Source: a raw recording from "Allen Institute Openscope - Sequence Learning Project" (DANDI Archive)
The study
Head-fixed mice on a running wheel passively watch three 2 s greyscale natural movie clips (A, B, C) while a multi-plane two-photon microscope images four visual cortical areas at two depths each. The collection was made to ask whether cortical neurons come to predict a learned sequence, and whether this is common to several areas.

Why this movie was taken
It is one recording of many, not chosen for what it shows. It is from a training session with no earlier A-B-C training on record: repeats 78-88 of 500, 8 min in. Awake female mouse 688425, 145 days old (Cux2-CreERT2;Camk2a-tTA;Ai93(TITL-GCaMP6f)); running speed 0 throughout. Posteromedial visual cortex (PM), 275 µm deep. GCaMP6f in upper-layer excitatory neurons brightens when a cell fires. Left: fluorescence. Right: same field as dF/F against each pixel's median in this clip, 0% (black) to +46% (white); flickering speckle is noise. Clips run back to back, first onsets A -1.2, B 0.8, C 2.8, A 4.8 s. 142 frames, 0 to 59.32 s, each averaging 4 raw frames (about 0.4 s); 1.2 µm pixels; motion-corrected by the authors, cropped, shrunk and smoothed; no bleaching correction.

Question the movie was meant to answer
Which cells change in brightness during the clips, when, and does any activity relate to clip identity or order?

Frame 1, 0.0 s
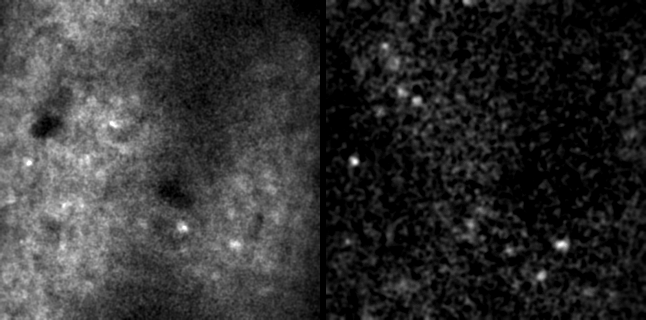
The tissue is a patch of posteromedial cortex, a higher visual area, where upper-layer excitatory neurons receive input from primary visual cortex and other regions and, through recurrent connections and local inhibition, usually fire sparsely. Spikes open calcium channels, and GCaMP6f reports the calcium rise by brightening within tens to hundreds of milliseconds, then fading over several hundred. Each frame therefore sums recent firing and cannot resolve single spikes. The diffuse glow is probably neuropil, the labelled dendrites and axons around the cell bodies. The sharp dark gaps are probably vessels, which lack sensor, and the broad dim band is probably the shadow of a vessel above.

The experiment asks whether these neurons prefer particular clips, and whether repetition makes them anticipate the next one. This mouse has no recorded earlier A-B-C training but has already seen 77 repeats today, and it is sitting still.

Clip A has been on for 1.2 s, and only a few cells or processes are above their own median: one near the left edge, a loose cluster upper left, and two toward the lower right. Other bright spots, such as the one just below the central vessel, show no matching dF/F rise, so they probably reflect high resting fluorescence. One frame cannot tie this activity to clip A rather than to spontaneous firing.

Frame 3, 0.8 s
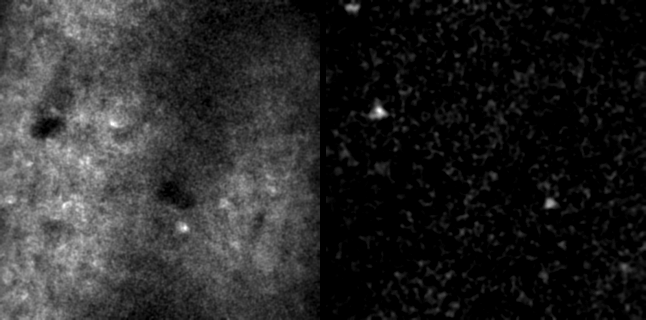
Different neurons take over as clip A runs out, while the earlier transients fade. A compact cell or process to the right of the central vessel brightens sharply at 0.4 s and is dimmer but still visible at 0.8 s, as expected from a brief burst followed by calcium clearance and GCaMP6f decay. The left-edge source stays bright through 0.4 s and is gone by 0.8 s. The brighter lower-right source is already fading at 0.4 s, and the upper-left cluster is largely lost by then.

The diffuse dF/F also falls by 0.8 s, probably because shared neuropil input has weakened, though a small axial shift of the brain could do the same. A new rise hugs the left vessel. It is probably a neighbouring cell: the field shifts sideways by less than half a micrometre, too little for a moving vessel edge to uncover a spot this bright.

Clip B begins at about 0.8 s, so this last frame cannot separate late A, early B or anticipation. Repeats are needed.

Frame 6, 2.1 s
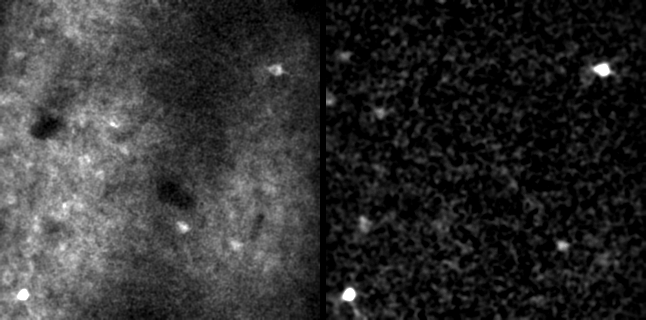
About 1.3 s into clip B, two widely separated neurons fire strongly within the same 0.4 s frame. One is at the upper right, the other in the lower-left corner; neither stood out at 1.7 s, and both reach the top of the dF/F scale at 2.1 s. The tapering extensions of the upper-right cell and a faint tail from the other suggest calcium also rose in proximal dendrites, as after a burst. Diffuse dF/F rises too, so shared input, from a moment in B or from a spontaneous network fluctuation, probably contributed.

Earlier in B, a different compact source near the upper-right cell flashes at 1.3 s and is nearly gone by 1.7 s. The source beside the left vessel dims gradually to 2.1 s, which favours a calcium transient over vessel motion without proving it. A lower-right source stays modestly active from 1.3 s.

If B drives the pair, they should fire again near 8.1 s.

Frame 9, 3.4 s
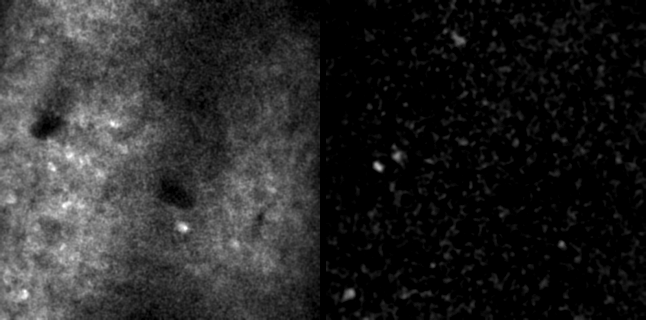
Activity passes from the widely separated pair to other neurons as clip B gives way to C. The upper-right cell fades at 2.5 s and is gone by 2.9 s, consistent with one brief burst. The lower-left cell stays at the top of the scale at 2.5 s and is still faintly raised at 3.4 s, so it probably fired longer or more strongly. The modestly active lower-right source flares at 2.5 s, late in B, then decays.

At 2.9 s, close to C onset, a loose group of cells or processes below the left vessel brightens together. The lower two are almost gone by 3.4 s, while two upper ones persist more dimly, suggesting different spike counts. The abrupt change of image could drive this, but so could late B or a spontaneous event; the next C onset, at 8.8 s, tests it.

Diffuse dF/F then drops sharply by 3.4 s, probably as shared neuropil input weakens, though axial movement remains possible.

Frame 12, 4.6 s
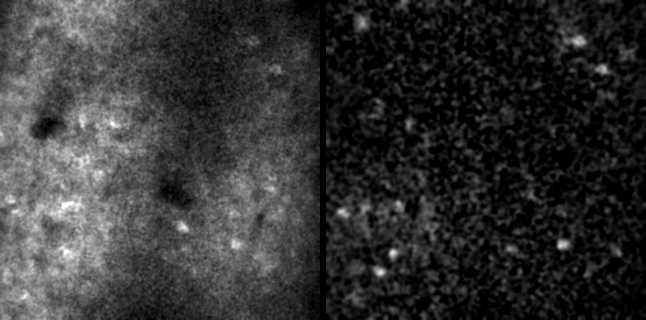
Late in clip C, the network goes quiet and then many neurons become active together. The vessel-side pair and the lower-left cell lose their remaining signal by about 4.2 s, as calcium clears. The upper-right cell that burst at 2.1 s fires again at 3.8 s, dims by about half at 4.2 s and returns at 4.6 s; a weaker source at lower left does much the same. Two brief bursts explain this, since a single transient would only decay. So the upper-right cell has now fired in both B and C.

At 4.6 s, scattered sources brighten at upper left, upper right, lower left and lower right, as diffuse dF/F rises, most clearly at lower left. Shared input or a spontaneous network fluctuation probably recruits them. The lower-right source, which flared late in B, flares again here, arguing against strict selectivity for B.

Clip A starts at about 4.8 s, and 0.4 s averaging may blur that boundary. Late C content, spontaneous activity and anticipation of A all remain possible; recurrence near 10.6 s would favour a sequence-locked response, without proving prediction.

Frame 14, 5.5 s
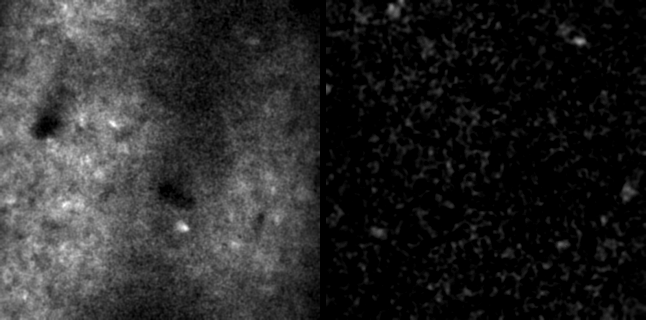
The joint burst subsides as clip A begins, so most of the neurons that fired together at the end of C probably did so only briefly. The upper-left source and the two brightest lower-left sources lose nearly all their signal by 5.0 s. The lower-right source fades more slowly, leaving only a trace at 5.5 s. One upper-right source dims, then brightens again modestly, suggesting renewed firing.

A few cells or processes rise later. One lower-left source, already faint at 4.6 s, strengthens at 5.0 s and is gone at 5.5 s, while a weaker one nearby appears and persists. At 5.5 s, others rise at the upper-left border and right edge. These could be early responses to A, but spontaneous firing remains possible.

Diffuse dF/F drops again by 5.5 s, about 0.7 s into A, much as it did 0.6 s into C. Falling neuropil input, perhaps through inhibition after a clip change, or axial movement could explain both.

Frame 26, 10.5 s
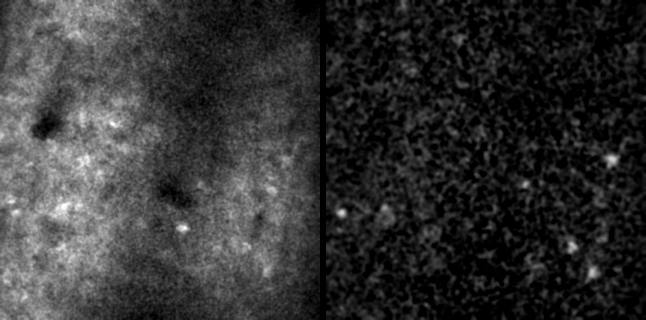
The second pass through the sequence brings back part of the first, so some activity may follow clip content. In the lower-left corner, a neuron starts to rise at 7.6 s and again reaches the top of the scale at 8.0 s, 1.2 s into B. It is still bright at 8.8 s and nearly gone by 9.7 s, much like the slow decay seen last time. Its earlier partner at upper right does not fire with it. Another source below the left vessel does, briefly, and so does a cell near the top of the field, more modestly (about 30%), so the joint event did not repeat as a whole.

Near C onset, scattered lower-left sources brighten again. A lower-right source also flares, as one did late in the previous B. After a lull at 9.7 s, diffuse dF/F and several sources rise again at 10.5 s, just before A, as they did at 4.6 s. That favours a response locked to late C, or shared input at that moment. Since C itself could drive it, and only two passes are in hand, it is not evidence of prediction.

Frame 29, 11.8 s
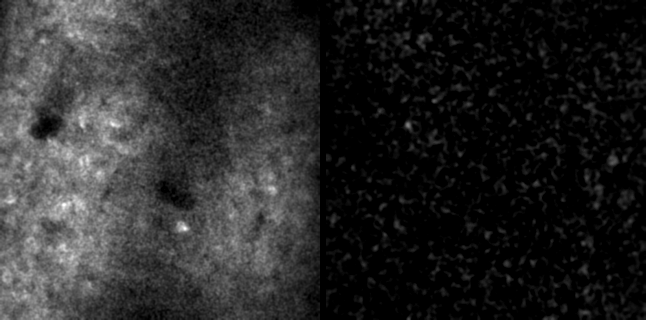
Activity passes through several neurons on the right as clip C gives way to A at about 10.8 s, and then the network falls quiet. The right-edge source and a smaller one beside the central vessel were already up at 10.5 s and strengthen at 10.9 s, so their firing began before A. An upper-right source first reaches the top of the scale at 10.9 s, too close to the boundary to assign to either clip. Another right-hand cell peaks only at 11.4 s, as those three fade, making it a better candidate for an early response to A.

By 11.8 s nearly every source is close to baseline and diffuse dF/F has dropped, as it did early in the previous A. A shared fall in input, perhaps through inhibition, could explain this. The last cell loses about four-fifths of its signal in 0.4 s, quick but possible for GCaMP6f after a brief burst, so no movement is needed to explain it. The next test is about 17.4 to 17.8 s.

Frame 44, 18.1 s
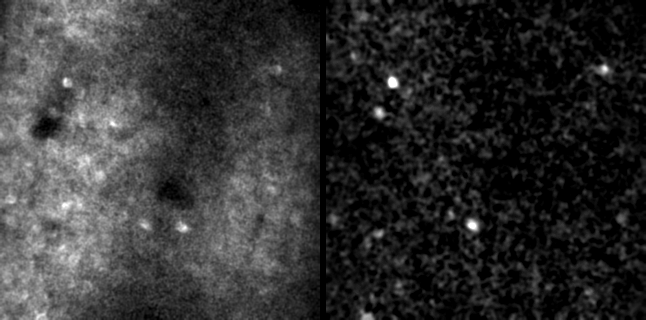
The network stays sparse through most of B and C, then particular neurons from the last switch fire again as C gives way to A. The vessel-side cell bursts at 13.0 s, just after B onset, and is still fading at 13.9 s. The cell near the top of the field rises at 13.9 to 14.3 s, at much the same point in B as at 8.0 s. The lower-left neuron stays at baseline, weakening its link to B. A fainter source at 15.1 s forms a ring, as expected when GCaMP6f fills a cell body but spares the nucleus.

From 16.4 s, still in C, a left-edge cell above the left vessel reaches the top of the scale. The upper-right cell that peaked at 10.9 s fires again at 16.8 to 17.2 s, and the right-hand cell that peaked at 11.4 s peaks again at 17.2 s. Their return favours input tied to late C or the change of clip, reaching some of the same cells. The vessel-side cell also fires here, so it is not selective for one clip.

At 18.1 s, 1.3 s into A, other cells fire above the left vessel, below the central vessel and at upper right. The one below the central vessel was weakly raised at the same point of A at 0.0 s. It was barely so at 12.2 s, so responses to A vary between passes, perhaps with spontaneous network state.

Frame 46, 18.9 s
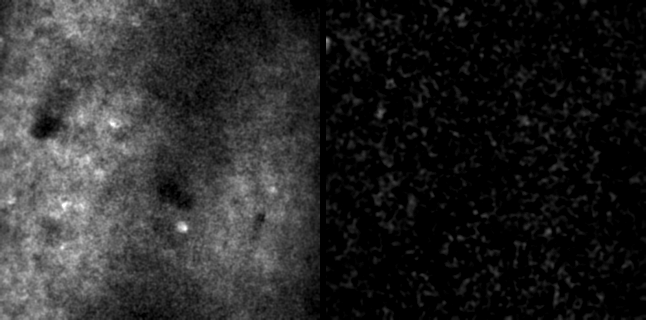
The network falls almost silent as clip A ends. The decline is already clear at 18.5 s, before B begins at about 18.8 s, so inhibition triggered by the change of clip cannot have started it. Shared input was more probably weakening within A, and diffuse dF/F drops in step, as it did at the first A-to-B boundary.

The cells above the left vessel and below the central vessel dim sharply by 18.5 s, and the upper-right source is lost, while the vessel-side cell fades more slowly and leaves a trace at 18.9 s. Two other sources, on either side of the left vessel, rise weakly at 18.5 s and are gone a frame later, suggesting few spikes.

The two strongest cells keep about a third and a half of their signal after 0.4 s, an ordinary pace for GCaMP6f once firing stops. A small vessel gap on the right keeps its contrast from 18.1 to 18.5 s, while most of the fall happens, and sharpens only at 18.9 s. Brain movement is therefore unlikely to be the main cause.

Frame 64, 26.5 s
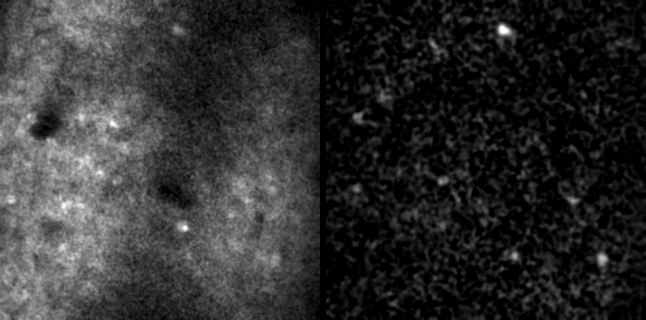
The lower-left neuron fires again in B, rising from 19.8 s, staying at the top of the scale from 20.2 to 21.0 s and then decaying, so it is still raised at 21.5 s. That matches its timing in the first two passes and partly restores the link to B. It shows no signal at 26.5 s, 1.7 s into the next B, so the drive succeeds in only three of five passes, probably depending on network state. A cell to the right of the central vessel, last active at 10.9 s, fires with it.

The top cell is the steadier one: it rises weakly at 19.8 s and strongly at 26.5 s, so it has now fired in four consecutive passes of B, and hardly at all in A or C. A response to something in B is the simplest reading.

At 22.7 s, just before A, the network is nearly silent, and the two right-hand cells seen at earlier switches rise only weakly at 23.1 s. This weakens the late-C rise.

At 24.0 s, 1.2 s into A, the cell below the central vessel reaches the top of the scale, as it nearly did at 18.1 s, and the upper-right cell that fired with it then follows at 24.4 s. The cells above the left vessel are different ones. Almost all are quiet by 25.2 s, when a neighbour of the top cell is active.

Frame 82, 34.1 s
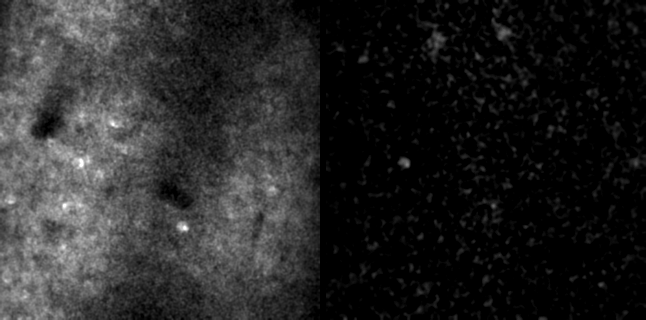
Activity again peaks around the switch from C to A, then becomes sparse. The right-hand cell rises at 28.6 s, just before A, and the upper-right neuron of the earlier switches nears the top of the scale at 29.0 s. Others brighten beside the left vessel, between the two vessels and at lower right, and diffuse dF/F rises. This is the fourth such rise in five C-to-A boundaries, and these two right-hand cells have taken part in the last four, weakly at 23.1 s. Input that reaches particular cells at that moment is therefore plausible, with late C, the cut to A and anticipation still inseparable.

At 30.3 s, 1.5 s into A, the field is nearly quiet, and the cell below the central vessel does not fire in this pass, so its response to A is unreliable. One cell between the vessels flashes alone at 31.6 s, early in B. Neither the lower-left neuron nor the top cell fires in this B.

The top cell had stayed raised from 26.5 to 27.8 s, suggesting continued firing across B into C. It rises weakly at 33.7 s, inside C, so it is not exclusive to B. A cell below the left vessel bursts to the top of the scale at 33.2 to 33.7 s, then is mostly cleared by 34.1 s. Diffuse dF/F is low at 27.8 and 34.1 s, but the right-hand gap is no sharper than usual, so weaker input is likelier than movement.

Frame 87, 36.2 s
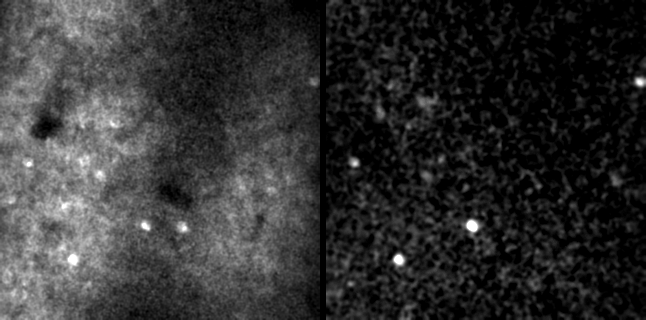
Firing passes from a few neurons on the right to a mostly different set, and the strongest new activity comes well inside clip A. The right-hand cell of the earlier switches jumps to the top of the scale at 34.5 s, late in C, stays bright to 35.3 s and then clears. Its burst preceded A's onset at about 34.8 s, so A cannot have started it, although in other passes it peaked after the cut. The upper-right cell follows at 34.9 s, as it has at most C-to-A switches, with one below the left vessel and a modest rise in diffuse dF/F. The vessel-side cell peaks only at 35.3 s.

At 36.2 s, 1.4 s into A, two compact cells go rapidly from near baseline to the top of the scale, one below and to the left of the central vessel, one at lower left. A left-edge cell rises more weakly, and a right-edge source that began at 35.8 s is still bright. Diffuse dF/F also rises, suggesting shared input. The cell below the central vessel is the one that fired at this point of A at 18.1 and 24.0 s and missed the pass between, so an unreliable response to A content is the better reading for it. The lower-left cell has no such history, and spontaneous recruitment remains possible.

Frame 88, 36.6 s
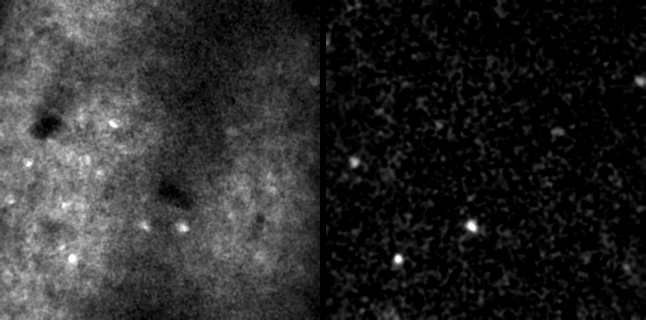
The shared drive behind the burst inside clip A appears to be over, and the cells it recruited are now mostly clearing calcium. The two strongest cells, at lower left and beside the central vessel, have shrunken, softer peaks at 36.6 s but remain well above baseline. That is slow for one GCaMP6f spike, so each probably fired a burst or added a few spikes. Saturation of the dF/F scale at 36.2 s hides how far they fell. The left-edge cell changes little, suggesting some continued firing, while the right-edge source dims and the weak sources between the vessels fade away.

Only a faint new source appears, at upper right. Diffuse dF/F falls just before B begins at about 36.8 s, as it did at the end of A near 0.8 and 18.5 s, which favours input weakening within A. The right-hand vessel gap loses a little contrast rather than sharpening, so nothing here points to movement.

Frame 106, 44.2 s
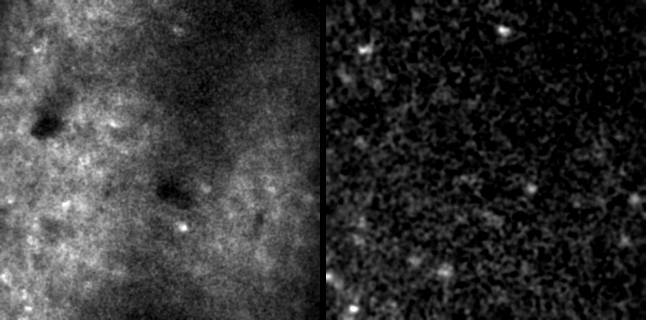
Firing passes through small sets of neurons, then a weak but widespread rise comes partway through clip B and brings back cells from earlier passes. At 37.9 s, 1.1 s into B, only faint sources remain. At 38.3 s, still in B, the cell to the right of the central vessel brightens with one near the lower edge and one at the left border, so C cannot have started this. The lower-left neuron reaches its peak only at 39.1 s, just into C, later than in its earlier bursts.

Late in C, at 40.4 s, the left-edge cell above the left vessel bursts to the top of the scale, as it did at 16.4 s, and others join weakly, including the right-hand cell. The vessel-side cell peaks at 41.2 s, and by 41.7 s, 0.9 s into A, it alone stands out, echoing earlier early-A lulls.

At 44.2 s, 1.4 s into B, scattered sources and diffuse dF/F rise together, suggesting shared input. The top cell fires, as in most passes of B, and so does the small lower-left-corner cell that fired beside the lower-left neuron at 20.2 s, while that neuron itself barely responds. The return of the same cells at the same point favours B content driving particular neurons, with network state setting how many respond.

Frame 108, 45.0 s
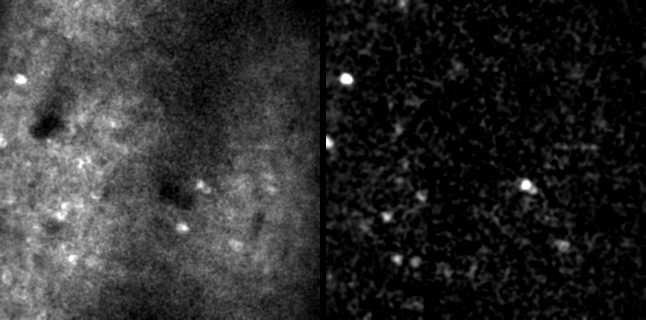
The weak, widespread rise in mid-B gives way to stronger firing in fewer neurons as C begins at about 44.8 s. At 44.6 s, a cell beside the central vessel reaches the top of the scale, and two near the left edge brighten, one above and one below the left vessel. All three are at or near the top at 45.0 s. Their rise probably began in late B, so C need not have triggered it, although 0.4 s averaging blurs the boundary. The upper left-edge cell resembles the one that burst late in C at 40.4 s, which argues against selectivity for one clip.

The central cell adjoins the source raised at 44.2 s, which probably remains as its dimmer neighbour. The top and lower-left-corner sources fade, while small lower-left cells and one at lower right are active at 45.0 s.

Diffuse dF/F falls at 45.0 s while these cells stay bright, suggesting waning shared input with continued local firing; axial movement may contribute to the drop.

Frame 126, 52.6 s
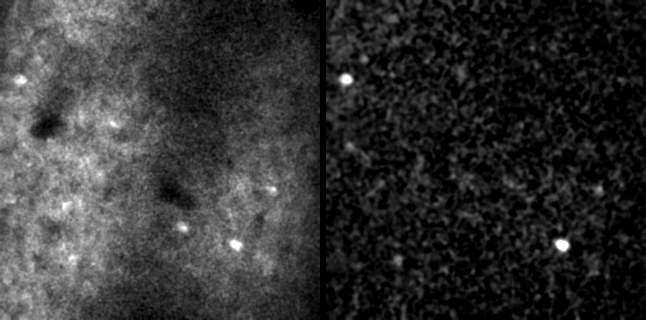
The network falls nearly silent in mid-C, is recruited again as C gives way to A, then passes through sparse firing until the next such rise. By 46.3 s the cells that peaked near C onset are back at baseline. Diffuse dF/F then jumps at 46.7 s, and at 47.1 s, 0.3 s into A, the upper-right cell of the earlier switches and the lower-right cell both reach the top of the scale. At 47.5 s only the lower-right cell is left, with diffuse dF/F low.

At 48.4 s, late in A, a lower-left cell reaches the top of the scale and decays slowly; two neighbours join by 48.8 s. At 50.1 s, 1.3 s into B, only weak sources remain and the top cell is silent, so mid-B drive fails in this pass. An upper cell between the vessels fires at 50.9 to 51.3 s, just after C onset.

At 52.6 s, about 0.3 s before A, the left-edge cell above the left vessel and the lower-right cell reach the top of the scale as diffuse dF/F rises. The left-edge cell has now burst late in C in three of nine passes (16.4, 40.4 and 52.6 s), so its response would be unreliable. The lower-right cell has fired in A, B and C, so it is not selective for one clip. Late-C drive still cannot be separated from anticipation of A or spontaneous recruitment.

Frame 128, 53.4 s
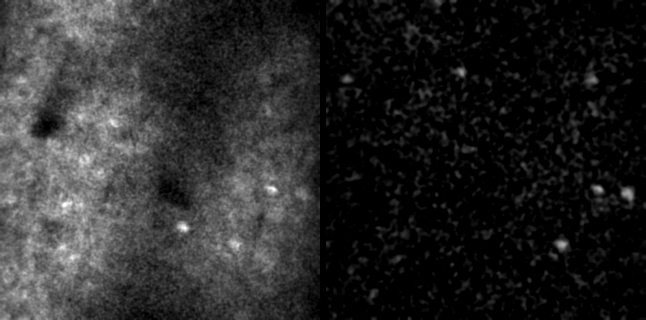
The recruitment at the end of clip C carries briefly into A, which began at about 52.9 s, and then shared input probably weakens. At 53.0 s the left-edge and lower-right cells are still at the top of the scale, so each probably fired a burst rather than a single spike. An upper cell between the vessels, with only a hint of signal before A, brightens clearly. The upper-right cell joins weakly, as it does at most C-to-A switches, and diffuse dF/F reaches its highest value of the minute so far.

By 53.4 s these sources dim or vanish and diffuse dF/F drops, about 0.5 s into A, resembling the early-A lulls at 5.5 and 11.8 s. The left-edge cell keeps about a third of its signal, an ordinary decay for GCaMP6f, so movement is not needed. Two neighbouring right-hand sources rise during this drop, so some neurons fire as the rest quiet. The inner one is the cell that peaked at 11.4 and 17.2 s, and the outer one was raised weakly in early A at 17.7 and 35.8 s. Their repeated timing makes a response to the cut or to the start of A plausible.

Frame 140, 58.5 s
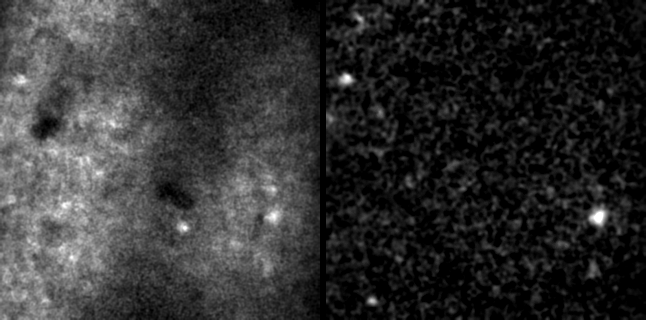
Some neurons now fire in more than one clip, while shared input probably rises again just before A. At 54.3 s, 1.5 s into A, a lower-left cell reaches the top of the scale, as it did late in A at 36.2 and 48.4 s, then fades by 0.3 s into B. The same cell peaks again at 56.8 s, as B gives way to C, together with the lower-right cell, so it is not exclusive to A. The top cell fires at 56.0 to 56.4 s, 1.1 to 1.5 s into B, its usual point.

A right-hand source bursts 1.2 s into B where the inner right-hand cell lies. Its centre is about 4 µm off, so it may be an overlapping neighbour. Even if it is the same cell, one burst in B does not cancel its repeated firing around the switch from C to A.

After a lull at 57.6 s, the left-edge cell above the left vessel fires at 58.5 s, about 0.4 s before A, as diffuse dF/F rises. It also fired late in C at 16.4, 40.4 and 52.6 s, making it the best current late-C candidate, though its firing near C onset at 45.0 s shows it is not exclusive. A different right-hand cell, up from 58.1 s, joins it this time, while the lower-right cell does not. Shared late-C input that recruits varying neurons fits this, but anticipation and spontaneous firing remain unseparated.

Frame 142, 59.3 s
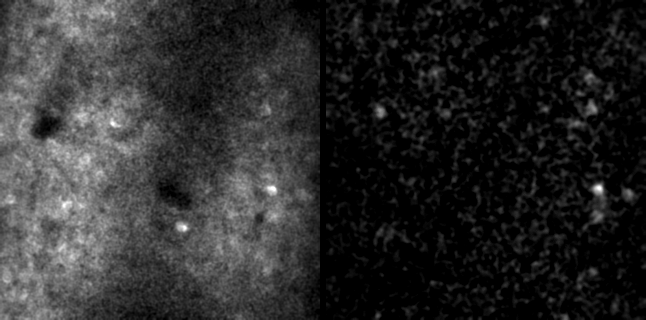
The recruitment at the end of clip C again gives way to a different set of neurons as clip A begins at about 58.9 s. The left-edge cell stays bright to 58.9 s and is nearly gone by 59.3 s. The right-hand cell that joined it fades over both frames, and both losses fit calcium clearance. A lower-right source, only faint at 58.5 s, peaks at 58.9 s. It is not the lower-right cell that flared at 52.6 s but one farther down, which also fired at 10.5 to 10.9 s and at 16.8 s, around the same switch. The vessel-side cell peaks with it, then dims.

At 59.3 s, 0.4 s into A, the inner right-hand cell fires again above the fading one, with the weaker cell toward the right edge and the upper-right cell. The first two also rose at this point in the previous A, so an early-A response is more plausible again.

Over the minute, particular cells mark the switch from C to A. The upper-right cell rose within about 0.6 s of A onset in eight of ten passes and stayed near baseline through B and the rest of A. The inner right-hand cell rose near the switch in eight of ten. This shows a response locked to that point of the sequence, but cannot establish prediction.

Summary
Upper-layer excitatory neurons in PM combine visual and recurrent input under local inhibition and usually fire sparsely. GCaMP6f shows the resulting calcium as brief transients. Over the minute, small sets of neurons fired, separated by near silence (11.8, 18.9, 45.4 s). Much of this firing followed the 6 s sequence: of 181 active spots, 66 repeated at that period, against 4 to 11 at nine wrong periods, and 16 survived correction against none.

Diffuse dF/F was about 2% higher around the switch from C to A than in the rest of the cycle, in all ten passes, though weakly near 23 and 35 s. Bursts also came inside A (36.2 s) and B (44.2 s). Diffuse signal often fell about 0.5 s into A. Shared input under changing network state probably explains these swings. Nothing strengthens steadily over the minute.

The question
The movie answers this in part. Some cells are tied to a moment in the sequence. An upper-right cell fired around A onset in eight of ten passes and stayed near baseline in B. A right-hand cell fired near the C-to-A switch in eight. The top cell fired in B in six of ten (8.0, 14.3, 19.8, 26.5, 44.2, 56.0 s). The cell below the central vessel fired strongly late in A at 18.1, 24.0 and 36.2 s. The lower-left neuron (2.1, 8.0, 20.2 s) and the left-edge cell (late C at 16.4, 40.4, 52.6, 58.5 s) were less reliable. In V1 too, movie responses are sparse episodes that vary from trial to trial (PMC8397750).

The link to order stays open. In a fixed order, clip content, the cut and anticipation coincide. Some cells fired before A, but late C could drive them.

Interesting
First, the top cell probably responds to B itself. In the same mouse's random-order session the next day, a cell at the matching place exceeded 20% in five of six B clips, after A, B, C or grey, and otherwise only in the decay just after a B. My confidence is high for clip identity, lower for stability, since the mouse was then running and had seen hundreds more repeats. Averaging over all sessions would test it.

Second, a compact spot just below the central vessel is twice as bright as its surroundings, varies by only 3% and is still there one and three days later. It could be an overfilled or unhealthy neuron, or autofluorescent material. Spectral imaging and histology would distinguish these.

Third, the falls in diffuse dF/F are probably mostly neural. The right-hand vessel gap does not sharpen with them (correlation 0.09), the field shifts sideways by less than 0.5 µm, and the compact spot dims less than the neuropil. A calcium-insensitive red label would settle any remaining axial movement.

